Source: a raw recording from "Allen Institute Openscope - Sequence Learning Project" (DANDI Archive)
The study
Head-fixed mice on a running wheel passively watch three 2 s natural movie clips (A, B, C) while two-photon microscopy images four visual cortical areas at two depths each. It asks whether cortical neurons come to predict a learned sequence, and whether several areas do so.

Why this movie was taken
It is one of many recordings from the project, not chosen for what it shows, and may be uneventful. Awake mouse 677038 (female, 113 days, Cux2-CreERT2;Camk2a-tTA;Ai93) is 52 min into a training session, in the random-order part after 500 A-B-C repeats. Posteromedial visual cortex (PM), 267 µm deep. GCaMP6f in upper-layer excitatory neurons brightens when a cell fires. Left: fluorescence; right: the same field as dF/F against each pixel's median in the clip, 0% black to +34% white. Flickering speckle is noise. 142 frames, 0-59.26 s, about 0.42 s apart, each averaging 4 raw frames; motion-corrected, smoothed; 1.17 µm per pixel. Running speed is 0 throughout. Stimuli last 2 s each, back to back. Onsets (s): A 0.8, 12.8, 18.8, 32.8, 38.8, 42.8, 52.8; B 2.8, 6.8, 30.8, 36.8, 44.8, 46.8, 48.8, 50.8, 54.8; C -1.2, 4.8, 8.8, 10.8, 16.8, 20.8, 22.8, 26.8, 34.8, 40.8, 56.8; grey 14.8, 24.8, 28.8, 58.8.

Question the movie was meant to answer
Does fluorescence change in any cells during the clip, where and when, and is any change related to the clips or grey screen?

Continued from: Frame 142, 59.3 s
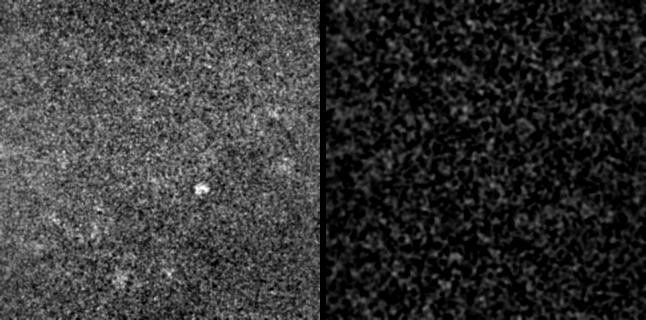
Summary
PM's upper-layer excitatory neurons receive visual input. Their spikes open calcium channels, GCaMP6f brightens as it binds the calcium, and pumps and exchangers then clear it. Here the population fired sparsely, in brief bursts that passed from cell to cell. An edge neuron lit its soma and apparent dendrites at 3.4 s; the dendrites had cleared by 4.2 s, the soma by about 5.9 s. The bright central neuron fired at 6.3-6.7 s, decayed over about a second, and showed no clear rise afterwards. Others took turns at 11.3, 12.6-13.0, 15.1-17.2 (two cells in grey), 17.7-18.5, 21.9-26.1, 34.0-35.3, 35.7-36.1, 39.1-39.9, 50.9, 55.1-55.5 and 57.2 s. One lower neuron was the most active, with clear signals at 13.4, 17.2, 19.8, 22.3-24.4, 31.1, 37.0, 43.3, 47.1 and 53.8 s. Most transients decayed with a time constant near one second, as expected after short bursts. The mouse stayed still, so running explains none of this. The whole field also brightened and darkened with a fixed course for each clip, by equal amounts in dark and bright tissue. That is most likely screen light reaching the detector.

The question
Partly answered. Fluorescence clearly changes in individual cells (3.4, 18.1, 22.3, 37.0, 47.1 and 53.8 s are the best frames), during every clip and in grey (15.1-16.8 s). A link between cells and stimuli is suggested for one cell but not established. The lower neuron rose 0.2-0.3 s into three of nine Bs (31.1, 37.0, 47.1 s) and within the first second of four of seven As (13.4, 19.8, 43.3, 53.8 s), but also fired in C and grey. Shuffling the stimulus order seldom reproduces such timing when time is cut finely (about 0.4-0.5 s), but does so more often with coarser bins, and the cell was picked for being active. None of those three Bs followed A, so they give no sign of sequence prediction. The field's brightness is firmly locked to the clips (B peaks 0.6-0.9 s in all nine times, grey is nearly flat), but its uniform, additive change points to screen light. Two other recordings of this mouse, in V1 and PM, show the same courses, and three from other mice do not show them clearly. It should not be read as a population response.

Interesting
1. The edge neuron's apparent dendrites brightened with its soma and faded first (3.4-4.2 s); a process beside the lower neuron also lit at 22.3-22.7 s. Spikes may invade dendrites during strong bursts, where calcium clears faster. I am moderately sure; depth shifts could mimic it, though the tissue moved less than a micrometre sideways. Faster volumetric imaging with a calcium-insensitive red label would test this.

2. The lower neuron produced far more transients than its neighbours, under every stimulus, after a nearly silent first 13 s. It may be an intrinsically excitable cell with broad tuning, one driven by internal state, or one that favours early A and B. I am fairly sure of the unequal activity, unsure of its cause. Aligning many trials from the full session with pupil size, and recording its spikes, would separate these.

3. The central body was usually the brightest at rest yet showed only one clear transient. It could be a neuron with high expression or disturbed calcium. The gradual decay of that transient makes purely autofluorescent material unlikely, but part of its glow could be autofluorescence. Imaging at a calcium-independent excitation wavelength, a spectral check for autofluorescence, and histology for nuclear filling would help.

